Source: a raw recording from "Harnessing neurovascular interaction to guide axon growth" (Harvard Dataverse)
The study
The authors grow microvessels from human brain endothelial cells (hCMEC/D3, unlabelled) and GFP-labelled human brain vascular pericytes in a collagen/hyaluronan hydrogel inside a microfluidic device, for use in spinal cord injury work. No neurons or axons are described in this assay.

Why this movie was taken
It is one of many stage positions recorded to measure microvessel permeability, with or without thrombin (10 U/mL). This one is read from its file name as grown without flow, perfused at 1 µL/min, with no thrombin named; day 5 according to the paper. 4-kDa FITC-dextran is perfused through the gel, outside the vessels. A single confocal plane is shown in grey (488 nm): GFP (bright cells) and dextran (diffuse) share one channel, and cells or lumens that exclude dye look dark. 61 frames, 59.9 s apart, 0 to 59.9 min; 0.82 µm/pixel. Time 0 is frame 1; perfusion onset is unrecorded. Images are smoothed and shrunk, with fixed contrast and gamma 0.7, and not registered, so gel or focus drift can move cells or take them out of the plane. An abrupt view change at frame 57 is an inferred sample or focus shift. The field need not contain a lumen.

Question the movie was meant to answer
How does dextran fluorescence change over time in the gel and inside any vessel lumen in the plane?

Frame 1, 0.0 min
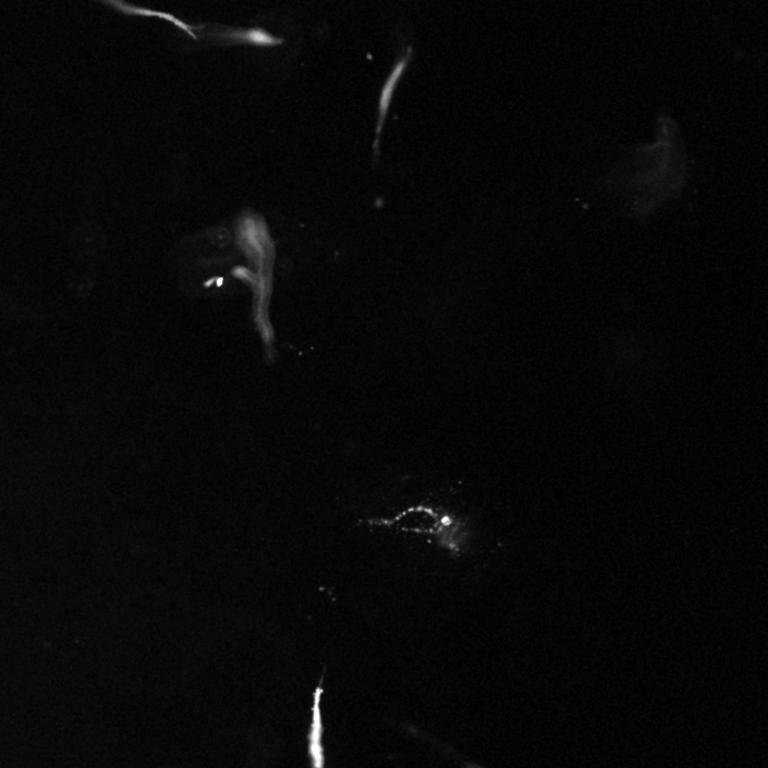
The system is a small piece of engineered brain microvasculature. Human brain endothelial cells assemble into tubes within a collagen/hyaluronan gel, and pericytes stretch along them or through the matrix nearby. In the body, tight junctions between brain endothelial cells restrict even small solutes, and pericytes help maintain that barrier. Here the test runs from the outside in: 4-kDa dextran, small enough to move readily through a hydrated gel, is supplied outside the vessels. A sealed lumen should stay darker than the gel as dye arrives, and a leaky one should fill. These vessels grew without flow, and no thrombin is named, so this probably reports baseline permeability.

At this moment the tracer has barely reached this plane, if at all, because the gel between cells is almost black. The signal is therefore mostly pericyte GFP. Several pericytes are slender and spindle-shaped, and one is branched, as expected of cells spread along fibres or vessel walls; fainter ones probably lie partly out of plane. One beaded outline with scattered puncta could be a fragmenting pericyte or GFP-bearing vesicles around an unlabelled cell. Without dye in the gel, unlabelled endothelium and any lumen have no contrast, so barrier function cannot yet be judged.

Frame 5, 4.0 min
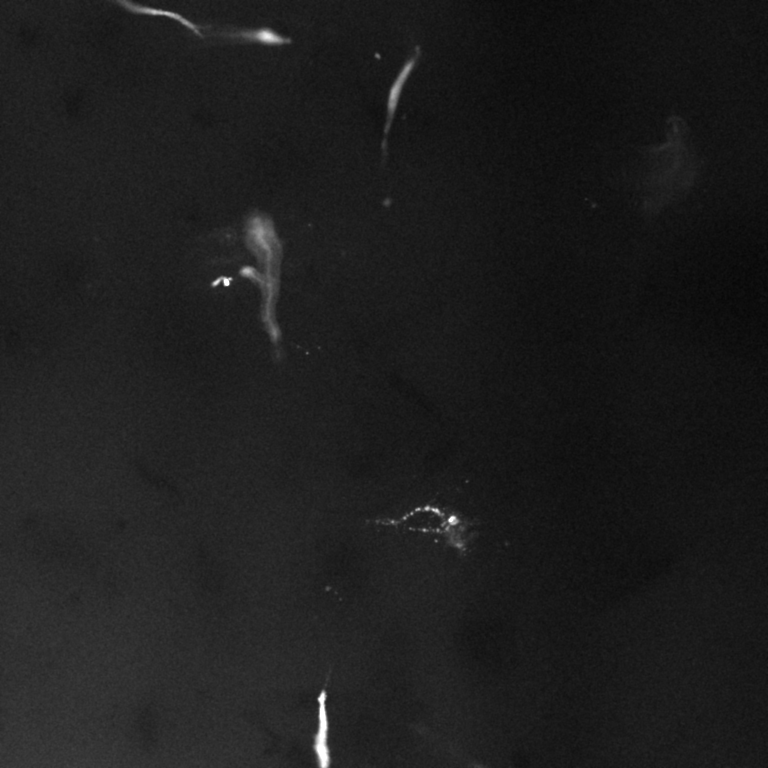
The dextran has now reached this plane and is spreading through the gel matrix between the cells. The matrix stays nearly black until about 2 min, lightens faintly by 3 min and clearly by 4 min. Dextran is highest on the side with the brightest spindle-shaped pericyte and low around and beyond the faint, broad pericyte across the field. That slope suggests tracer entering mainly from one side, probably by diffusion with some flow through the gel. A 4-kDa dextran would meet little resistance in such an open, hydrated mesh.

As the dye arrives, between 2 and 3 min, the gel and its cells shift together by about 4 µm, away from the dye-rich side. All the pericytes keep their shapes, so this is the whole gel or stage moving, not migration. The timing suggests incoming fluid pressing on a soft gel, though a stage movement would look the same.

The dye also begins to reveal what GFP could not: faint rounded and elongated shadows where it is excluded. These are probably unlabelled endothelial cells with intact membranes, or thin vessel segments, some partly out of plane. None yet shows a clear wall around a lumen, so exclusion here is not evidence of a tight barrier.

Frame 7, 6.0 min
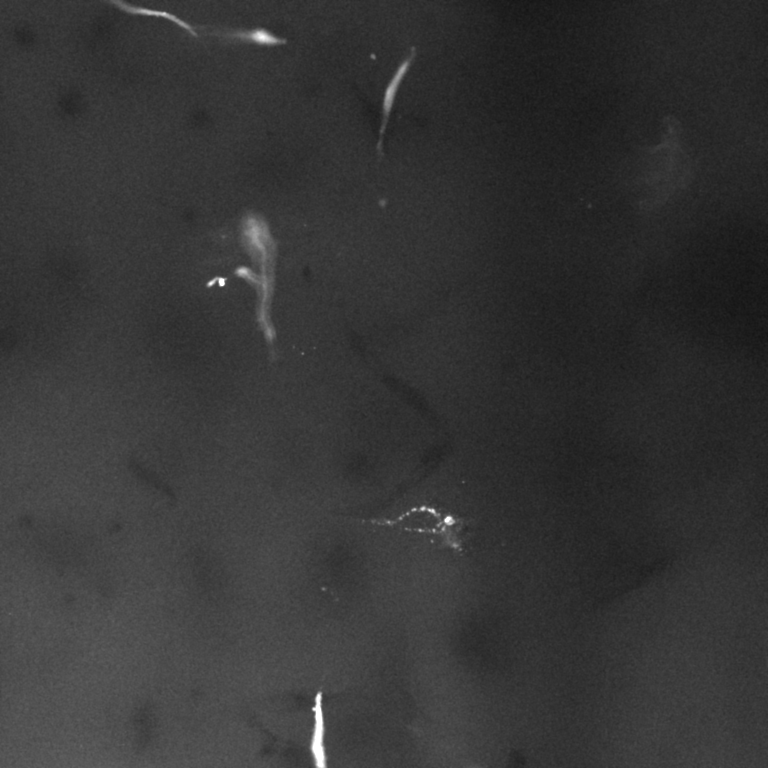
Dextran keeps loading the gel, more than doubling between 4 and 6 min, and has now reached the far side, where the matrix around the broad, faint pericyte lightens but still lags. The slope persists without a sharp front, which fits diffusive spread from one side, though slow flow through the gel could contribute. A darker patch beyond that pericyte may be a slower-filling region or out-of-plane cells.

As the surrounding dye rises, unlabelled cells become easier to see. A bent, slender shadow now extends from the gel near the branched pericyte toward the beaded GFP outline, and other elongated and round shadows sharpen in place. These are probably spread or rounded endothelial cells, or thin cords, whose membranes exclude dextran. The strand's approach to the beaded outline is compatible with GFP debris or vesicles lying against an unlabelled cell, but does not prove it.

No shadow resolves into a wall around a lumen, so the dye is reporting exclusion by cells, not yet barrier tightness. The pericytes keep their shapes and move back together by about 3 µm, so the gel is partly recovering from its earlier shift, as an elastic matrix would; a stage movement remains possible.

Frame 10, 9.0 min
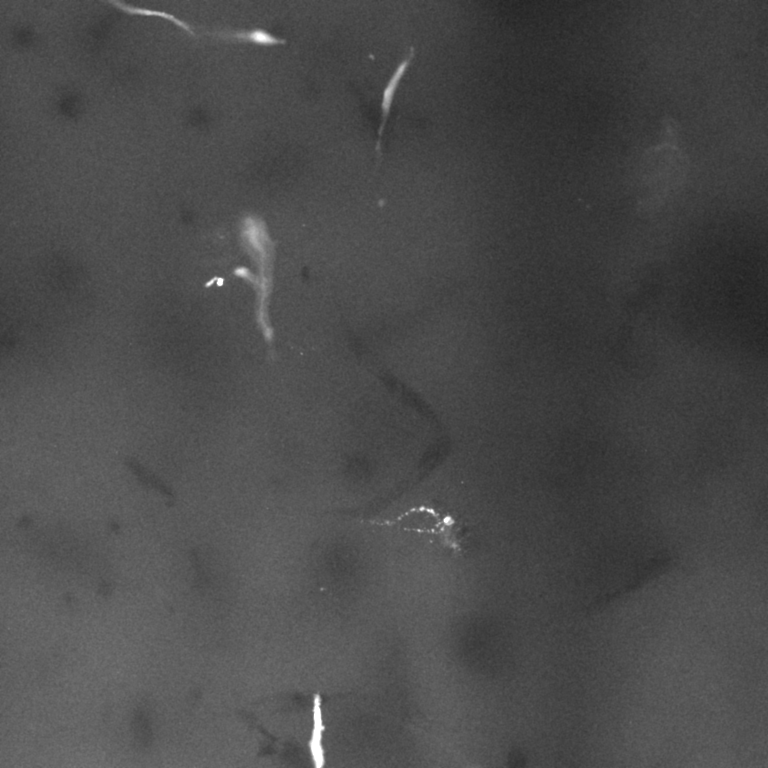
The gel keeps loading with dextran at a steady pace, gaining about 60% between 6 and 9 min with no sharp front, which still fits diffusion through an open mesh, perhaps with slow flow. The far side is catching up: its signal rises about 1.8-fold while the dye-rich side rises about 1.5-fold, the order expected if tracer enters from one side and reaches the rest later. A dim band has become obvious between the beaded outline and the elongated far-side shadow, with brighter matrix beyond it. The band rises about 1.7-fold, in step with its place between the two sides, so it looks dimmed rather than filled from a second direction; dye-excluding material out of focus or uneven illumination could do this. The patch beyond the faint pericyte also stays dark but brightens as fast as the far-side gel, which argues against slow filling.

The bent strand now reads as nearly continuous, without visible dye entry, and shadows sharpen beside two spindle-shaped pericytes. Unlabelled endothelial cells probably lie against them, though dim pericyte processes could look similar. Still no wall encloses a clear lumen, so permeability remains untested here.

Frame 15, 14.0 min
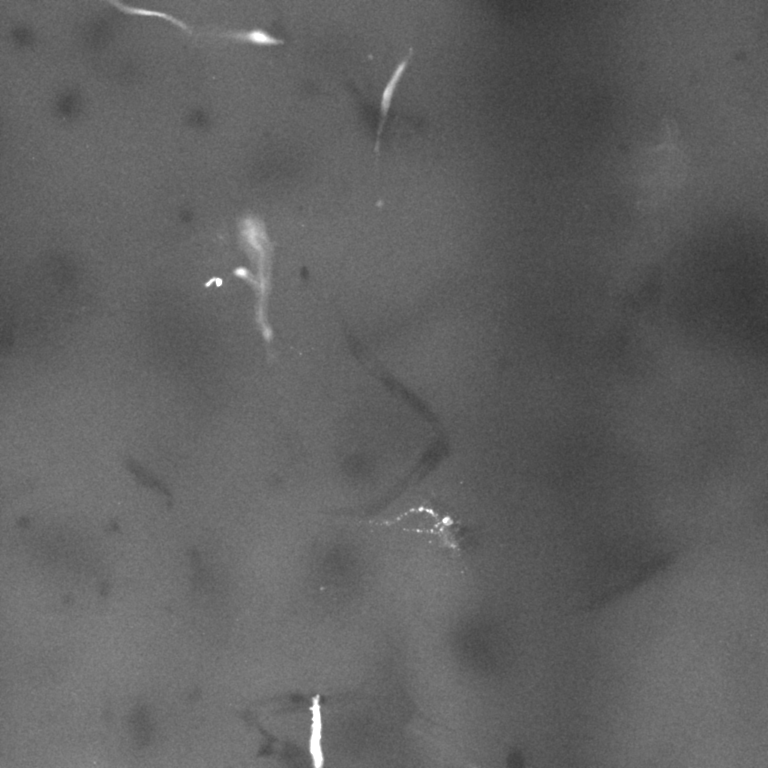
Dextran is still loading the gel, rising about 40% between 9 and 14 min, and the far side continues to catch up with the side the dye came from. The dim band between the beaded outline and the far-side shadow brightens by about half, as fast as the gel just beyond it. It is therefore filling on the same schedule as its neighbours and only looks darker, which fits something dimming the signal there: dye-excluding material outside the plane, a device structure, or uneven illumination. A last strip of gel reached from two directions should instead have been running late.

The patch beyond the faint pericyte also rises with the surrounding gel while staying darker by a similar proportion. Blurred dye-excluding material above or below the plane, or shading, explains that better than dye slowly entering a compartment.

The bent strand and the branching shadows beside two spindle-shaped pericytes stand out more clearly as the surrounding dye rises, probably intact, spread endothelial cells or thin cords. Their outlines hold, so better contrast, not growth, explains the change. No clear lumen is resolved, so permeability remains untested.

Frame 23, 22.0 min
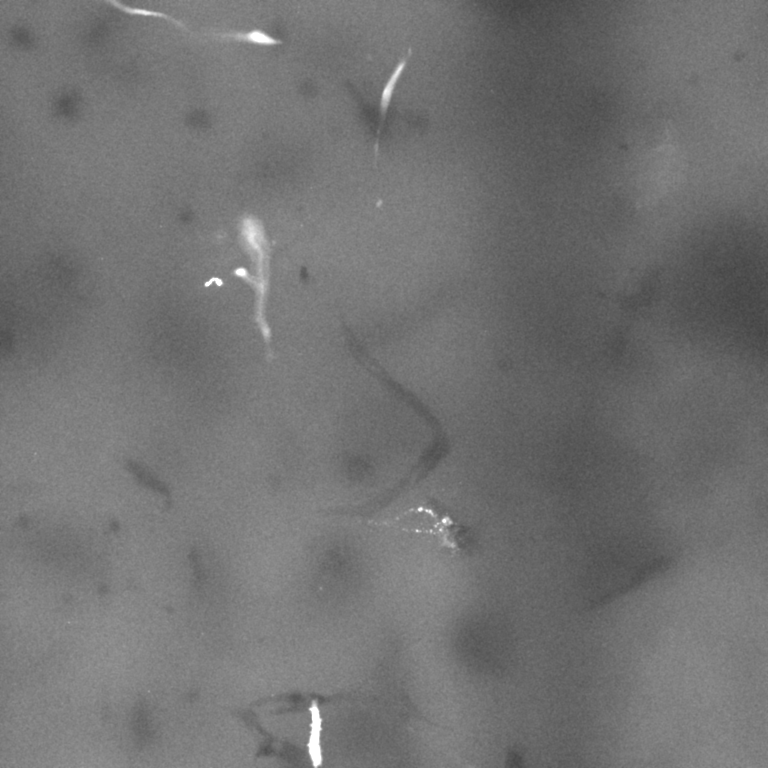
Dextran continues to build up in the gel, by about a quarter between 14 and 22 min, but each minute now adds less than half of what it did at 6 to 9 min. A small tracer loading an open mesh would slow in this way as the gradient driving it shrinks. The dim band brightens in proportion with its flanks and still crosses the whole field as a straight stripe. A delayed strip of gel would be catching up, so a fixed dimming is more likely. Similar straight dark bands cross other fields of these static devices, which makes a shadow from a device structure at least as plausible as a vessel. The patch beyond the faint pericyte also brightens in step yet stays darkest. The faint pericyte itself is blending into the dye: its weak GFP now barely exceeds the dextran signal, which need not mean GFP loss.

The bent strand keeps its course. Just past its bend a pale slit, nearly as bright as the gel, runs between two darker edges about 8 µm apart. This could be gel between two overlapping cell processes, a fork, or a narrow lumen. A dark, probably unlabelled cell now stands out beside the beaded GFP, supporting debris or vesicles against a neighbour. Without a resolved lumen, permeability remains untested.

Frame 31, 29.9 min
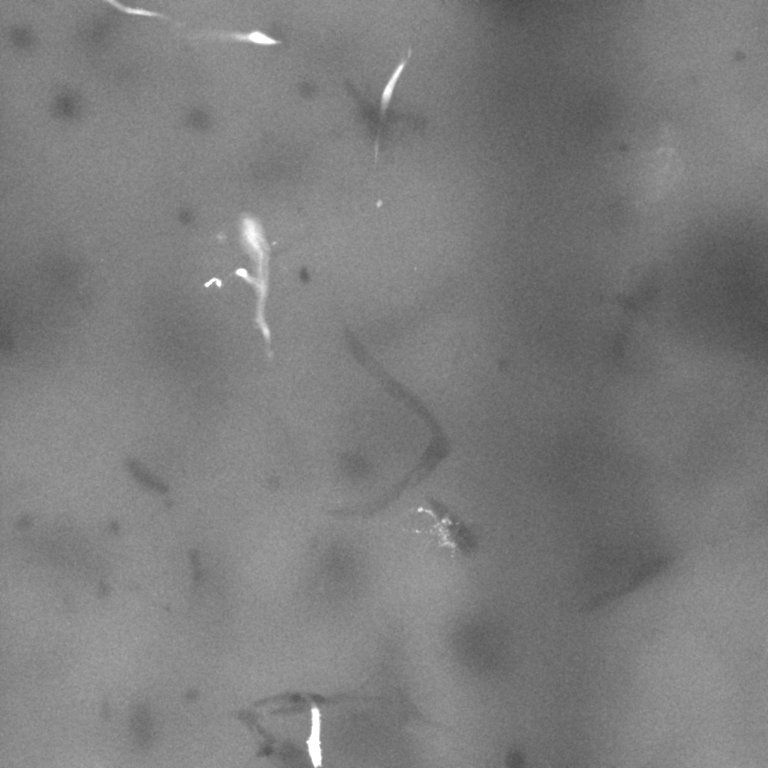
The gel is still gaining dextran, by about 15% between 22 and 29.9 min. Loading has slowed, as expected when the gradient driving diffusion shrinks, but it has not stopped. The dim band, its flanks and the patch beyond the faint pericyte now rise by nearly the same proportion, so the gel is filling together and the band's deficit is a constant fraction of the signal. That is what a shadow or a fixed volume of dye-excluding material would give; it does not identify a vessel.

The bent strand looks more evenly dark along its length, because patches that were darkest earlier have paled and paler stretches have filled in. The pale slit just past its bend persists between its two darker edges at the same relative brightness. Overlapping or forked cell processes with gel between them remain as likely as a narrow lumen. Beside it, the beaded GFP loses its far outline and roughly two-fifths of its signal while the adjoining dark cell shows more of its length. The change is gradual and the branched pericyte sharpens over the same minutes, so slow focus drift probably explains it better than fragmentation or engulfment. A fine GFP thread also comes into view, joining the branched pericyte's side branch to a bright piece that had looked detached. No lumen is resolved, so permeability remains untested.

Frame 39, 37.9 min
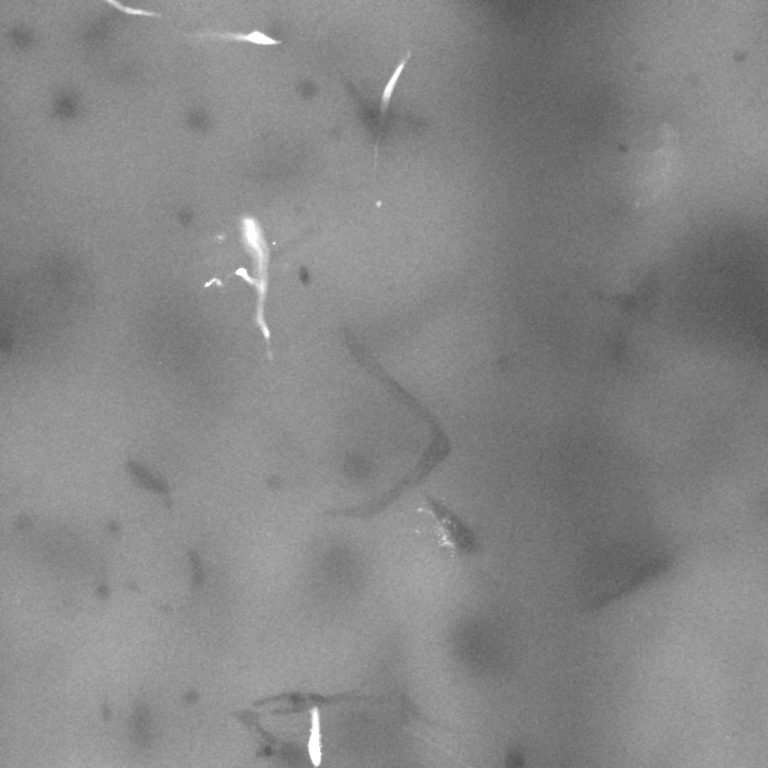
The gel goes on loading between 29.9 and 37.9 min, gaining about 10% at an almost constant 1.2% a minute, so matrix and supply are not yet in balance. The rise is the same everywhere, including the dim band and the patch beyond the faint pericyte. Dye is no longer reaching one part of the field later than another. A slowly rising supply concentration would lift the whole gel in this way, as would the late stage of diffusion into a thick gel. The band and patch keep a constant fractional deficit, which favours shadowing or fixed dye-excluding material over slow-filling gel.

The dark cell beside the beaded GFP now shows a fuller spindle outline, and the GFP on its edge falls by nearly half. The branched pericyte sharpens over the same minutes, so continuing focus drift explains this better than puncta being lost or engulfed. The thread linking that pericyte's side branch to its outlying GFP piece is now plain, so the piece is probably part of a thin process. The spindle stays dark after half an hour in dye, which suggests an intact membrane and little dextran uptake; whether the puncta lie on or inside it remains open.

The bent strand also still excludes dye, but no enclosed lumen is resolved, so vessel permeability remains untested.

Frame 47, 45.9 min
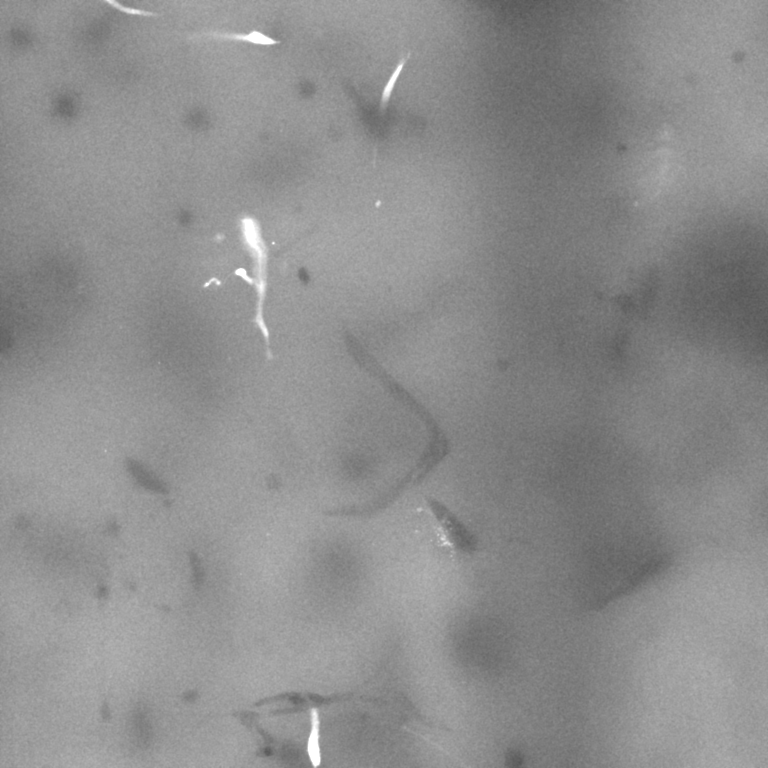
The dextran is still rising, by about 8% between 37.9 and 45.9 min, with the gain tapering over the last few minutes. The gel may therefore be approaching its limit, but it has not been flat over this interval. Every part of the field rises by nearly the same proportion. The dim band and the dark patch beyond the faint pericyte keep their fractional deficits, which continues to favour shadowing or fixed dye-excluding material over gel that fills late.

The unlabelled cells still exclude dye. The bent strand keeps its course and its contrast with the gel, and the spindle beside the beaded GFP stays dark, with no progressive filling that would suggest membrane failure. The pale slit just past the strand's bend remains at about the same relative brightness while the surrounding dye rises. It is therefore not closing or filling, and probably already holds gel or is blurred with it. The far-side shadow keeps its length and shape. The beaded GFP has stopped fading, and the branched pericyte changes little, so the focus drift seen earlier seems to be easing. No lumen is resolved, and barrier permeability remains untested.

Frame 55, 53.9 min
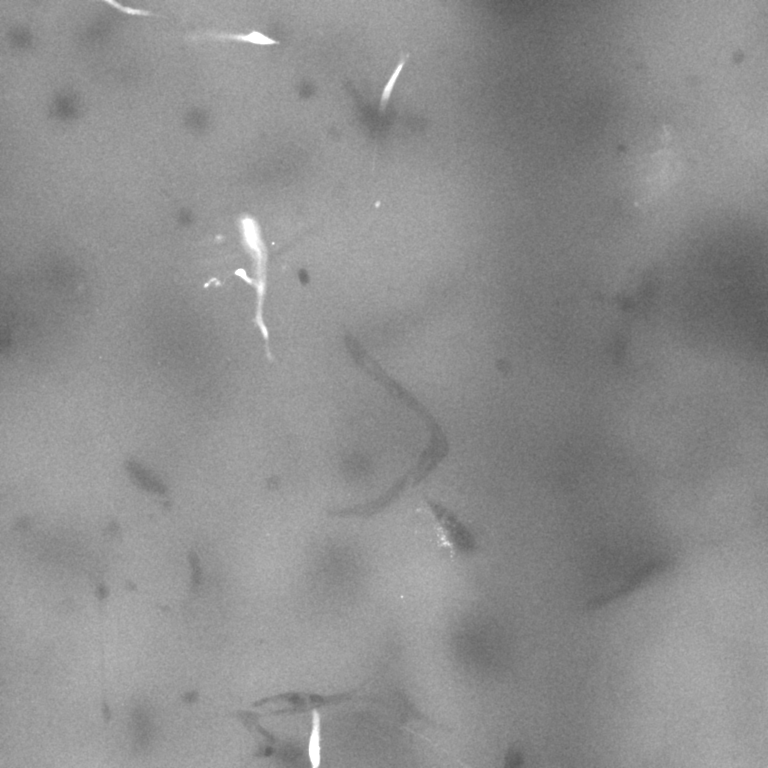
The dextran has stopped rising: over these eight minutes the gel gains less than 1%, after climbing about 1% a minute before. An approach to equilibrium should fade gradually, but this rise ends within a few minutes. Another position in the same device levels off at about the same time. The cause is therefore probably shared, such as a supply that stopped changing, rather than this patch of gel alone reaching saturation. The dim band and the patch beyond the faint pericyte keep their deficits on the plateau, as shadowing or fixed dye-excluding material would.

The bent strand and the spindle beside the beaded GFP still exclude dye after most of an hour, consistent with intact, probably endothelial, membranes. The far-side shadow is unchanged, which gives no sign of retraction or regrowth. The pericytes hold their shapes. The branched one's outlying GFP piece is still joined to its side branch by a fine thread, so it looks like a thin, partly out-of-plane process and not a piece breaking away. There is no sign of active migration. With no resolved lumen, permeability remains untested.

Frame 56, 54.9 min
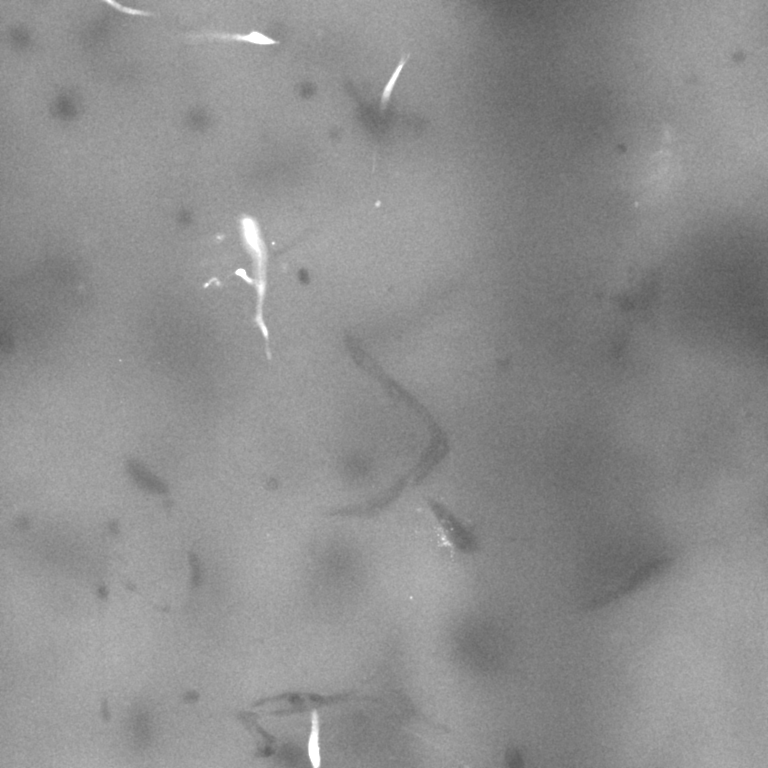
The system holds its steady state over this minute. Dextran in the gel neither rises nor falls detectably, and the dim band and the patch beyond the faint pericyte keep their deficits, so shadowing or fixed dye-excluding material still explains them best.

The unlabelled cells, including the bent strand and the spindle beside the beaded GFP, still exclude dye, consistent with intact membranes. The puncta on that spindle dim by about a quarter while a hooked shadow beside the lowest spindle-shaped pericyte becomes a little clearer. Opposite changes within a minute suggest a slight focus change rather than GFP loss or new processes. The branched pericyte keeps its side branch and the thread-linked GFP piece beside it.

Beside the lowest pericyte, dark strands flank narrow slits about as bright as the gel. These could be gel between cell processes or a dye-filled lumen; without a resolved wall, permeability remains untested.

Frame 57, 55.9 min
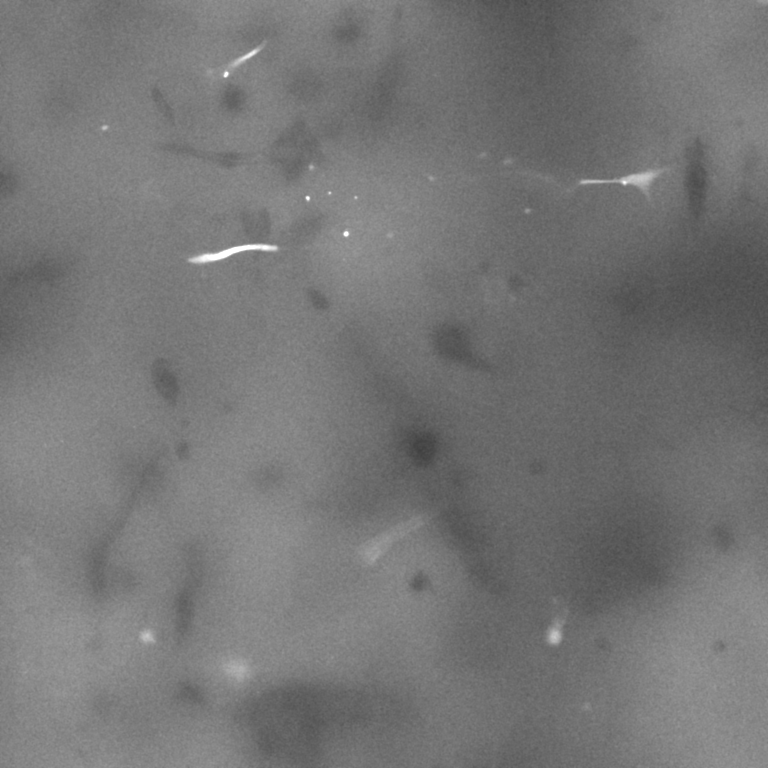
The cells have not rearranged: within one minute the optical plane has jumped to another depth of the same gel. The branched pericyte and its sharp neighbours are replaced by others, including a smooth, slender pericyte and one with a triangular body and a long, thin process. Neither migration nor growth works that fast. The bent strand's upper arm and the cells around the lowest pericyte survive as blurred shadows in place, so the shift is mainly in focus, not sideways. Another position in this device jumps at the same frame, so the refocus was shared.

The gel looks about a quarter dimmer, and by a broadly similar fraction across the field. Dye could not wash out so evenly in a minute; the new depth probably returns less light. Here too, unlabelled cells exclude dye, among them a tailed cell and a spindle near the triangular pericyte, suggesting intact membranes at both depths.

The dim band and dark patch stay broad and in nearly the same place while the cells change. They are therefore unlikely to be thin cells or a vessel close to either plane, and a shadow from a device structure or large out-of-plane material is more likely. No lumen is resolved, so permeability remains untested.

